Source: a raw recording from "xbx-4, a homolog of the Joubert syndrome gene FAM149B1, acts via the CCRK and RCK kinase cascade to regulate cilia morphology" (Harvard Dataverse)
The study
The authors study XBX-4, the worm homolog of the Joubert syndrome protein FAM149B1, in sensory cilia. The collection holds live recordings of GFP-tagged XBX-4 in amphid, phasmid and AWA cilia, in wild type and dyf-18 mutants, made for kymographs and particle velocity measurements. Recordings filed as not moving or discarded are included, so movement should not be assumed here.

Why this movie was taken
It is one of the dyf-18(ok200) recordings of the AWA olfactory neuron in the head; DYF-18 is the worm CCRK kinase. Grey is XBX-4::GFP (488 nm), from a gpa-4-derived AWA promoter (promoter and tag order inferred from the file name). Dendrites and tissue autofluorescence may also appear. Single plane, one panel, 512 x 512 px, 0.133 µm per pixel; 400 frames, 0.301 s apart, 0 to 120.0 s. No stimulus is recorded; age, immobilisation and body orientation are unknown. Lightly smoothed, fixed contrast with gamma 0.52 (brightest spots may clip), no bleach correction. The stack was probably motion-aligned, so shifting black edges and whole-image jumps or rotations can be artefacts.

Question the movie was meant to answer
Where is XBX-4::GFP in and near AWA cilia without normal DYF-18, and does any of it move along them; if so, in which direction and how fast?

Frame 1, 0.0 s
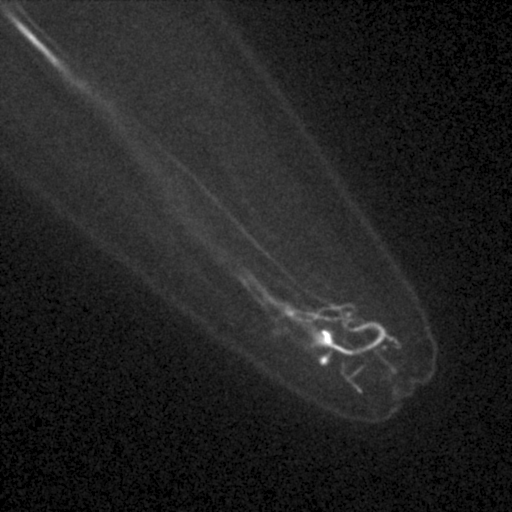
The AWA olfactory neuron extends a dendrite to the nose, where its cilium branches into fine filaments enclosed by the amphid sheath glia and displays receptors for volatile odorants such as diacetyl. In *C. elegans* cilia, intraflagellar transport (IFT) carries cargo outward on kinesin-2 motors and back on dynein. DYF-18/CCRK, known to act with the kinase DYF-5/MAK, helps restrain cilium length and organise motors and axonemal microtubules. The movie asks where XBX-4 sits without normal DYF-18, and whether it rides IFT or merely occupies the cilium.

At the start, XBX-4::GFP reaches well into the ciliary region in this mutant, so entry does not strictly require normal DYF-18. The strongest pool, probably a ciliary base or periciliary compartment, leads into a thick, curving process about 14 µm long that appears to be a main ciliary trunk. Thin branches and loops surround it, along with short straight segments a few micrometres long that may be branches partly out of the plane. A second bright spot about 3 µm from the first could be another base or a swelling. Dimmer, smoother signal follows the dendrites back toward the cell bodies, which lie outside the field. A single frame shows distribution, not movement, and without wild type I cannot call this shape or base enrichment abnormal.

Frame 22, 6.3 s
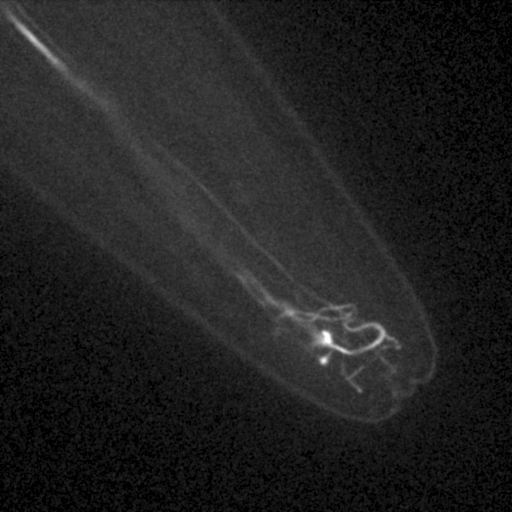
XBX-4 is travelling along the AWA cilium without normal DYF-18. Over these six seconds packets of XBX-4::GFP move outward from the bright basal pool, at about 0.4 µm/s in the first few micrometres, about 0.6 µm/s near the trunk's outer bend and about 1.3 µm/s further out. One bright train covers about 8 µm along the strand beside the trunk, heading back toward the dendrite, and another leaves the trunk's folded end for that strand. The strand therefore looks like the cilium's own distal part, folded backward.

This is the range of anterograde IFT. In phasmid cilia slower kinesin-II brings trains through the transition zone and is gradually replaced by faster OSM-3 (PMC11043347); a similar handover could explain the acceleration, although no motor is labelled here.

The basal pool, the stalked spot and the trunk keep their places, so trains ride over a larger standing pool. The fine segments near the nose fade and sharpen slightly, fitting small focus drift better than growth or retraction.

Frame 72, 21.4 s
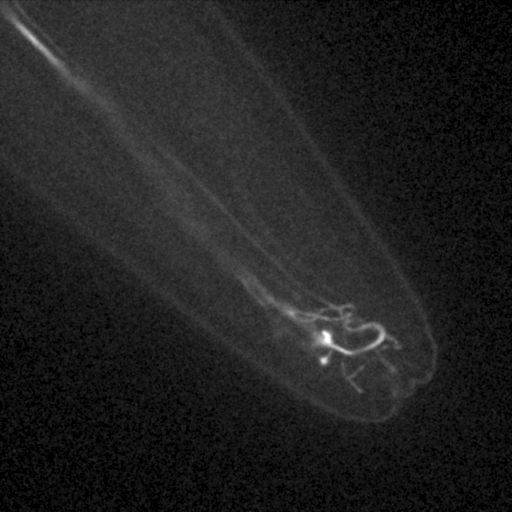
The AWA cilium exports XBX-4 steadily along its length during these 15 seconds. Outward trains run at about 0.4 µm/s near the base, 0.6 µm/s before the outer bend and 1.15 to 1.3 µm/s beyond it, and about five enter the folded-back strand beside the trunk. Their regular succession and consistent speed fit directed IFT better than diffusion. No comparable return stream is resolved.

Despite this traffic the basal pool, stalked spot and trunk keep their positions, with no net extension or retraction. Signal falls only by some 5 to 10%, which bleaching or focus drift could explain. Outward delivery must therefore be balanced by return that is too dim or dispersed to see, or be small compared with the standing pool; clipping could hide small changes at the base. The thin dendrite fades slightly and some distal filaments blur or sharpen, probably from slight flexing or focus drift.

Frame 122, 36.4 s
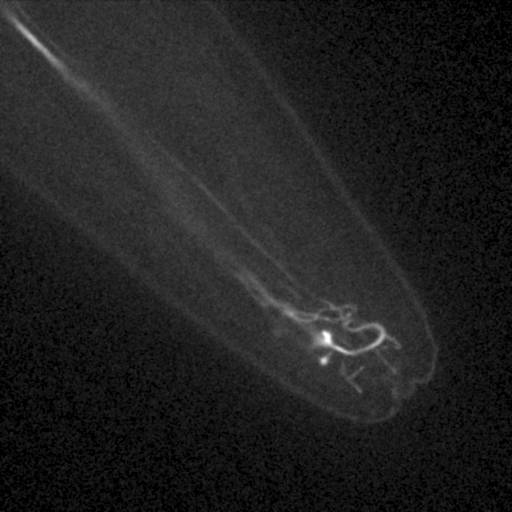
XBX-4 trains now show that the AWA cilium is much longer than its thick trunk. One bright train lies about 14 µm from the base at 21.4 s, rounds the trunk's fold, runs along the upper strand and reaches the bright spot on the dendrite at about 32 s, moving at about 1.25 µm/s. Others follow the same route. The trunk, the hook and the upper strand therefore form one process that doubles back toward the dendrite, close to 30 µm in all. DYF-18 is known to act through DYF-5 to restrain cilium length and shape AWA cilia (PMC9391949), so an overlong, folded cilium is plausible in this mutant.

Nearer the base, trains still move outward at about 0.4 µm/s. The basal pool, stalked spot and trunk hold their places with only slight dimming.

AWA neurons come as a left-right pair, and a second, thinner dendritic track converges on the folded strand. It carries no resolvable trains and may simply cross it. A filament near the nose looks more continuous, probably through flexing or focus.

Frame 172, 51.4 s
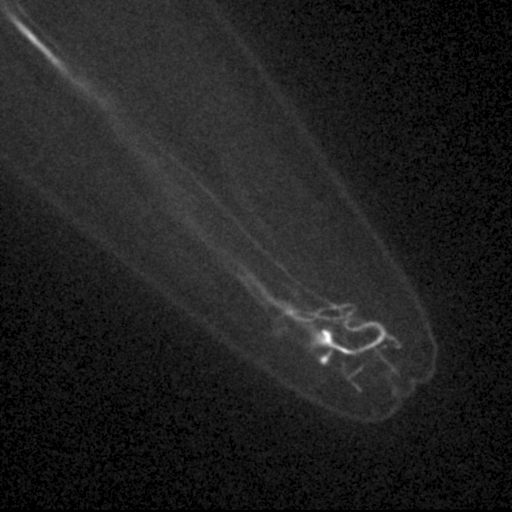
The AWA cilium keeps sending XBX-4 outward, with about six trains entering the folded strand in these 15 seconds at about 1.25 µm/s, after slower passage of 0.35 to 0.4 µm/s near the base. The basal pool and trunk still lose little signal, so this delivery is matched by unseen return or is small beside the standing pool.

The hook between trunk and folded strand looks round near 42.7 s, open near 43.5 s, rounder near 47.9 s and flatter at 51.4 s. Passing trains brighten short stretches of the strand in turn, which, with small focus changes, can alter its apparent outline without remodelling. The thin second dendrite can be followed almost to this strand, but the trains in the strand arrive from the trunk, so the meeting is probably a crossing.

The second bright spot keeps a short stalk that points toward the proximal trunk, making a swollen side branch likelier than a separate base, though overlap could mimic this.

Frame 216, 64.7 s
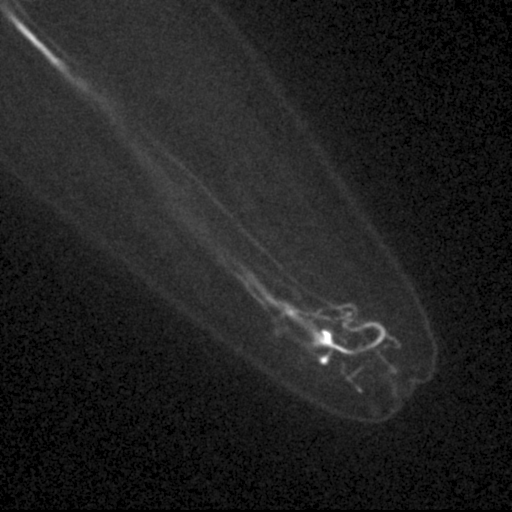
XBX-4 trains continue outward through the AWA cilium until the view changes abruptly at the end of this interval. Before that, about four trains enter the folded strand at about 1.2 µm/s, and packets leave the base at about 0.4 µm/s, so transport is unchanged.

At 64.7 s, within one 0.3 s frame, the dendrite sharpens behind the basal pool and XBX-4::GFP forms a nearly continuous track from the thick dendrite into it, supporting that pool as the dendrite tip and ciliary base. Just behind it, the signal resolves into two closely spaced strands. The middle of the trunk dims as the base and stalked spot brighten. A change in focal depth or tilt explains this, because no train moves fast enough to fill the dendrite in one frame.

The hook beside the trunk varies between rounder and flatter before this, partly as trains light up different stretches. This reversibility argues against branch remodelling.

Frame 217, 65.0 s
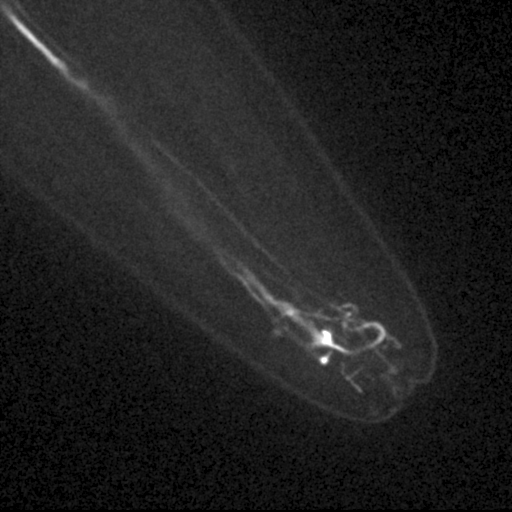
The AWA dendrite and ciliary base swing further into focus during this single 0.3 s step. The basal pool brightens by about 15%, the stalked spot and the dendritic spot by about a quarter, and the two strands behind the base sharpen, while the middle of the trunk dims by about 15% and the thin second dendrite fades. Opposite changes in parts of one cilium, far too fast for protein to redistribute, point to a tilt or depth change of a few tenths of a micrometre rather than to loading or unloading of XBX-4.

The two clearer strands may be the dendrite and a neighbouring process. A thin lower strand also runs from the dendritic bright spot, about 6 µm behind the basal pool, toward the hook; it could be a separate process or an overlap.

XBX-4 trains, moving at 0.4 to 1.3 µm/s just before, would advance only about 0.1 to 0.4 µm here, and the focus step masks them.

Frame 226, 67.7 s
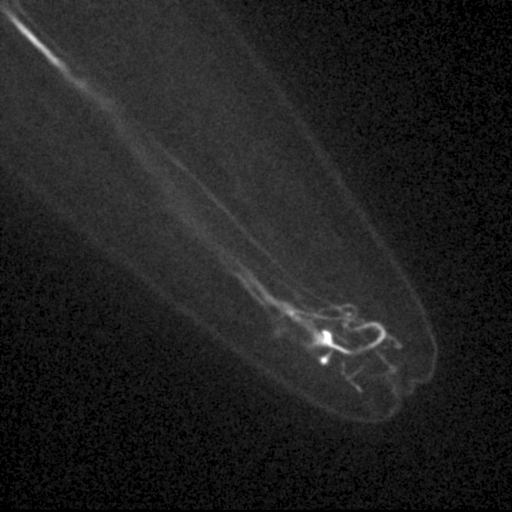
The AWA cilium returns toward its earlier view during these 2.7 s. The basal pool, the stalked spot and the dendritic spot lose 10 to 20% of their brightness, while the middle of the trunk regains most of what it had lost at 65.0 s. Reversal within seconds confirms that this was a passing tilt or focus change; XBX-4 was neither loaded at the base nor cleared from the trunk. The thin second dendrite becomes traceable almost to the folded strand and a filament near the nose sharpens, as the faint spots beside the first dendrite dim, which fits the same tilt.

The lower strand from the dendritic bright spot still reaches the hook, so several processes meet there in projection. A small bright spot within the hook stays put for most of the interval, when a train at the distal speed would cover over 3 µm, so it is a fold, a crossing or a stationary accumulation.

The changing focus prevents trains from being followed cleanly here.

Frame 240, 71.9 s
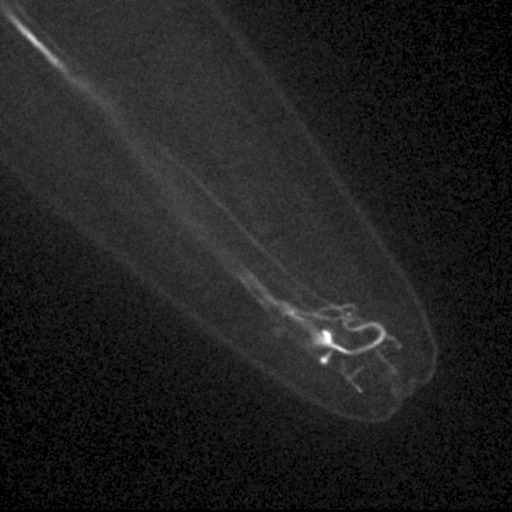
With the focus settling, XBX-4 trains can be followed again in the AWA cilium. Over these 4 s two run along the folded strand toward the dendrite at about 1.15 µm/s, covering about 4 to 5 µm each, while packets nearer the base move outward at about 0.35 µm/s and at 0.6 µm/s before the outer bend. Transport therefore carried on through the disturbance.

The basal pool and stalked spot dim a little further and the trunk brightens, completing the return to the earlier view. The upper strand looks narrower and flatter, and a filament near the nose dims; the body wall shifts by no more than about 0.2 µm, so only a slight tilt is needed.

The distal trunk is seen bending back toward the folded strand more continuously, matching the path the trains take. The bright spot within the hook stays near the fold as trains pass, supporting a crossing or stationary accumulation.

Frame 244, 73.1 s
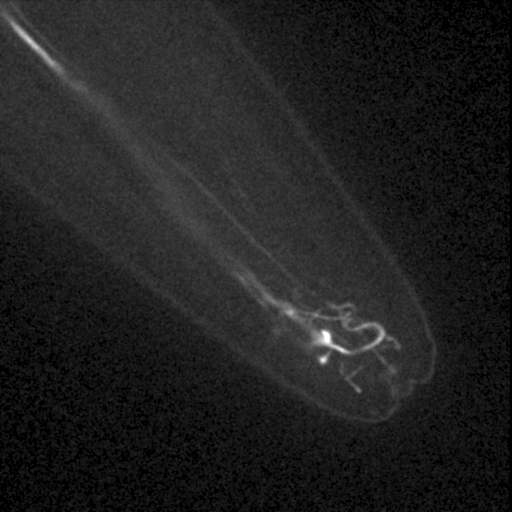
One XBX-4 train advances by about 1.5 µm along the folded strand in this 1.2 s, having been traced steadily at about 1.2 µm/s since the focus settled. Trunk packets just before the outer bend continue at about 0.55 µm/s. The basal pool, stalked spot and trunk otherwise keep their positions and strength, so the moving fraction is small beside the standing pool.

The upper strand loses its closed outline, leaving a short wavy segment above a clearer lower strand, and the last stretch of the thin second dendrite fades, while short segments toward the nose sharpen slightly. The body wall shifts by about 0.3 µm at most. A small tilt, together with a train brightening one stretch of the strand, explains this better than branch loss.

The lower strand runs from the dendritic bright spot almost to the fold. Some of the loop's outline therefore comes from crossing processes, but the trains show that its upper part is the trunk's own continuation.

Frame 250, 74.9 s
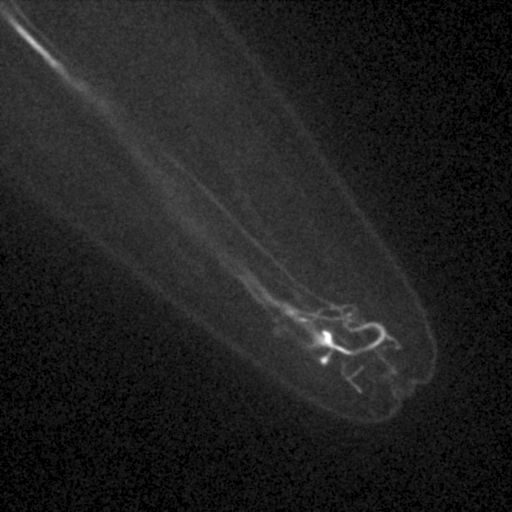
The same XBX-4 train moves on through the folded part of the AWA cilium over these 1.8 s, reaching about 26 µm from the base, close to the dendritic bright spot, still at about 1.2 µm/s. Packets in the proximal trunk advance more slowly, at about 0.5 to 0.7 µm/s, so the cilium keeps its slow inner and fast outer transport zones.

From about 74 s the thin second dendrite appears to run almost without a break into the upper strand, which was cut off from it at 73.1 s. Trains enter that strand from the trunk's fold and none is resolved in the thin dendrite, so this join is more likely a crossing in projection than the second neuron's cilium. The upper and lower strands enclose a small eye-shaped gap before meeting near the fold.

The body wall shifts by only about 0.1 to 0.2 µm while the basal pool, stalked spot and trunk stay put, so a slight tilt probably reconnected the view.

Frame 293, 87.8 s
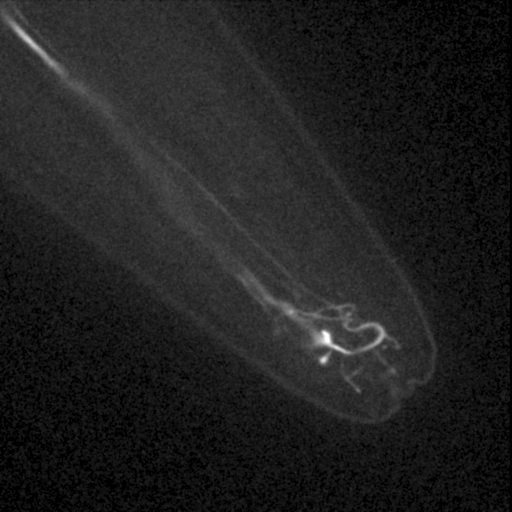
XBX-4 traffic in the AWA cilium is mostly outward over these 13 s, but a probable return trip now appears. About five trains enter the folded strand at about 1.25 µm/s, after leaving the base at about 0.35 µm/s. Between about 82 and 86.5 s one packet instead moves from near the dendritic bright spot back toward the fold, over about 8 µm at about 1.7 µm/s, crossing outward trains. That speed and direction fit retrograde IFT on dynein, although a single track leaves doubt.

The basal pool, stalked spot and trunk keep their places, so return flow, visible or dispersed, must largely balance delivery.

The upper strand looks smoother with a hook near the fold, and the eye-shaped gap between it and the lower strand persists from about 81 s. The short segments toward the nose dim, probably from a small tilt with some bleaching. A faint spot stands apart beside the trunk's distal offshoot at 87.8 s and may be a branch seen end-on.

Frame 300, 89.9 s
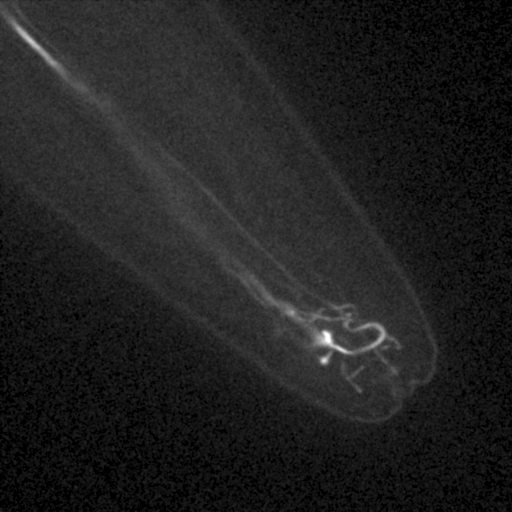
The AWA cilium goes on moving XBX-4 outward in these 2 s: a bright packet creeps away from the base at about 0.45 µm/s, while another beyond the outer bend advances at about 1.05 µm/s toward the fold. The basal pool, stalked spot and trunk stay in place at similar strength.

The upper strand turns wavy again and loses its smooth hook, and the second dendrite becomes traceable up to it, repeating the view near 75 s. Since trains in this strand come from the trunk, the repeated join is better read as a crossing that shows at this tilt. The eye-shaped gap is less clear, so it probably depends on projection and on which stretches are lit by trains.

The faint spot that stood apart at 87.8 s now lies on a short segment joining the trunk's distal offshoot. It is therefore more likely part of a small side branch than a free particle. A filament toward the nose also looks more continuous, and a small tilt explains this better than growth.

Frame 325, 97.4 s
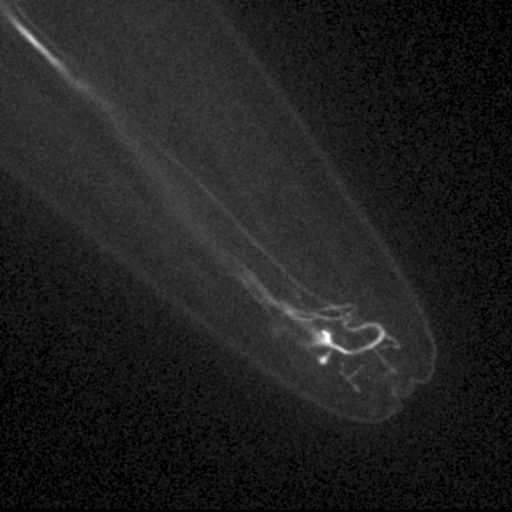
XBX-4 trains cross the outer half of the AWA cilium steadily over these 7.5 s. Two bright ones can be followed through the fold and along the returning strand at about 1.05 µm/s, slightly slower than before, while signal in the middle of the trunk moves outward at about 0.55 µm/s. Packets next to the base are faint now, suggesting fewer or dimmer departures. The basal pool, stalked spot and proximal trunk neither fill nor drain markedly; the outer bend dims by about 15%.

Beside the trunk, the lower strand becomes smoother and can be traced from the dendritic bright spot almost to the fold, while the upper strand flattens and runs nearly parallel to it. Trains use the upper strand; none is resolved in the lower, which may be a separate process. Short segments toward the nose dim and one breaks up as faint signal behind the basal pool clears. With a body wall shift of about 0.3 µm, a small tilt fits better than protein moving between branches.

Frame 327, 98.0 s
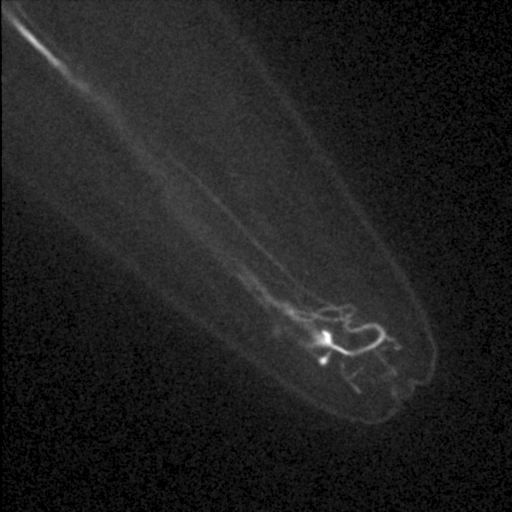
XBX-4 trains are under way in the AWA cilium during this 0.6 s, including two in the folded strand, each advancing only about 0.7 µm at the pace of about 1.15 µm/s they keep around this moment. The basal pool, stalked spot and trunk stay in place at similar strength.

Beside the trunk, the upper and lower strands, nearly parallel at 97.4 s, bow apart by 98.0 s and enclose the eye-shaped gap again. The parallel course was therefore a passing view and adds little to the case for separate processes. The gap's return within two frames fits crossing processes seen at a slightly different tilt, with the upper one carrying trains that brighten it in patches.

One short segment toward the nose becomes traceable further back toward the trunk, while the filament beside it fades. The body wall hardly moves, by about 0.1 µm at most, so a slight change of tilt or focus is enough to explain these exchanges, and protein need not have moved between branches.

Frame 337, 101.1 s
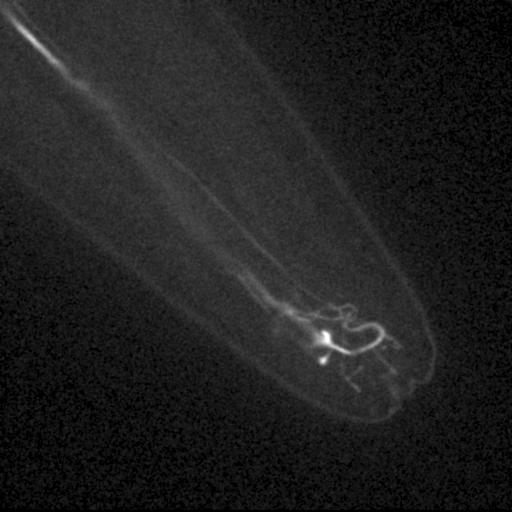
XBX-4 keeps moving outward in the AWA cilium over these 3 s. A bright train covers about 4 µm of the folded strand at about 1.25 µm/s, heading for the dendritic bright spot, and another approaches the fold from the trunk's outer part. Packets before the outer bend move at about 0.6 µm/s. The basal pool, stalked spot and trunk stay in place at similar strength, so the standing pool still far exceeds what is seen moving.

The strand's distal hook looks rounder and the eye-shaped gap smaller, while the last stretch of the second dendrite fades. Toward the nose, one filament sharpens as the short segments beside it dim. Train passage and a slight tilt explain these changes better than growth or local protein loss.

A faint spot again stands apart beside the trunk's distal offshoot, much as at 87.8 s. Its return at the same place, while true trains travel several micrometres, favours part of a fixed side branch.

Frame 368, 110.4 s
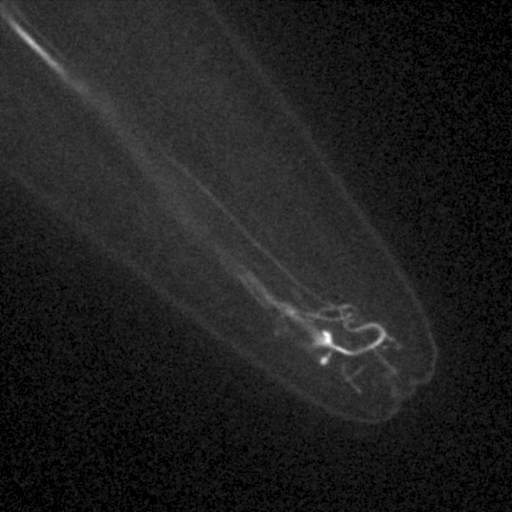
The AWA cilium continues to send XBX-4 outward, with about three trains entering the folded strand over these 9 s. They run at about 1.2 µm/s there, after about 0.35 µm/s near the base and 0.6 µm/s before the outer bend, so the same slow-to-fast pattern persists late in the recording. The trunk holds steady, but the basal pool and stalked spot dim by roughly 10 to 15%; bleaching or focus drift could cause this, as could slow loss.

The rounded hook opens into a flatter, forked end by about 104 s, and by 110.4 s the second dendrite is again traceable almost to the folded strand. Toward the nose, one filament runs more continuously from the trunk's outer bend, while the forked segment can be followed back toward the proximal trunk. This strengthens the first note's reading of these segments as ciliary branches partly out of plane. A slight tilt probably exposes existing branches; no advancing tip suggests growth.

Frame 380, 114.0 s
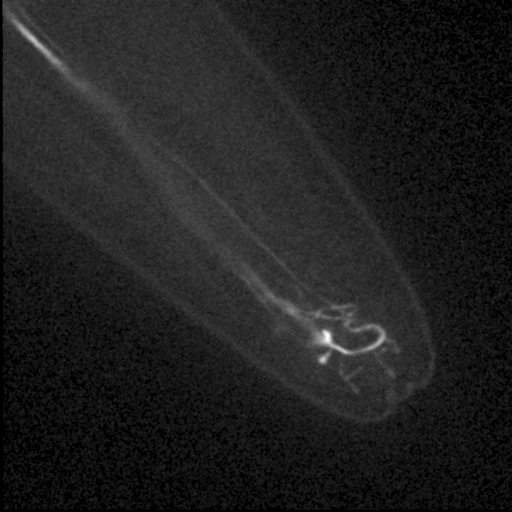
XBX-4 trains still travel outward through the AWA cilium, at about 1.1 µm/s in the folded strand, until the view shifts in the last frame. At 114.0 s the trunk's outer bend dims by about a fifth within 0.3 s, the stalked spot and the strand near the dendrite dim too, and the body wall and nose outline shift by about 0.3 to 0.5 µm. The suddenness, and the steady signal in the proximal trunk, point to a tilt out of the focal plane rather than to XBX-4 leaving the bend.

Toward the nose, the small side piece that lay apart at 110.4 s now meets the longer segment beside it in a V. The two are therefore probably arms of one forked branch, although overlap could look the same. The filament from the trunk's outer bend dims, and the stalked spot looks less compact with its stalk still visible, supporting a swollen side branch. The dendrite behind the base narrows to a smoother strand, again fitting a change of plane.

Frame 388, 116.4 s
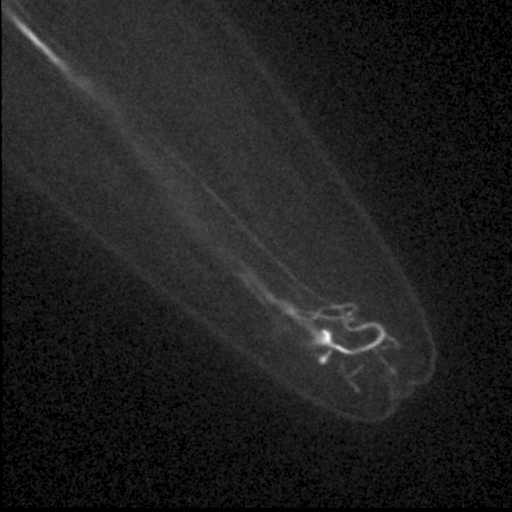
The AWA cilium's outer bend sinks further out of focus and then recovers within these 2.4 s. Its XBX-4::GFP signal falls to about 70% of its level just before 114 s, then returns almost fully by 116.4 s, and the stalked spot dips and recovers partly with it. A dip this brief, seen in one arc of a continuous trunk whose proximal part keeps its strength, means a tilt and not a gap in the protein supply.

Outward movement in the folded strand is still faintly visible at about 1.2 µm/s, but the shifting focus hides trains in the trunk.

The second dendrite becomes traceable to the folded strand, whose end rounds into a hook, repeating the views near 75 and 90 s; because trains reach the strand from the trunk, this again looks like a crossing. Toward the nose, the side piece meets the longer segment partway along it, so a side arm on one branch describes it better than my earlier V.

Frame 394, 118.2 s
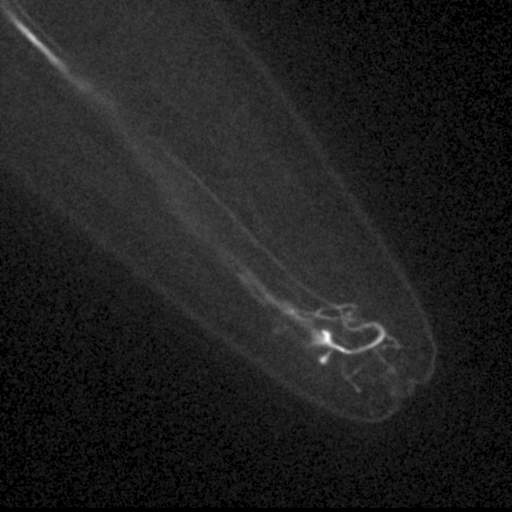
The AWA cilium is back in a stable view over these 1.8 s, with its basal pool, stalked spot and trunk near their previous strength. Outward trains are fainter than earlier but still suggested in the folded strand, at about 1.2 µm/s; near the base none is resolved in so short a stretch.

The second dendrite now runs as a nearly unbroken line for about 30 µm up to the folded strand, the longest stretch yet. It is probably the other AWA neuron's dendrite, or a thin process alongside, but no moving XBX-4 is resolved in it, and the strand it meets is supplied from the first neuron's trunk. Continuity in one plane therefore does not show that the two are joined.

The strand's rounded hook flattens, and faint spots reappear beside the first dendrite behind the basal pool. Toward the nose, the side piece and the filament from the outer bend dim, while the longer segment can be followed further back toward the trunk. These opposite changes fit a small tilt better than growth or protein delivery.

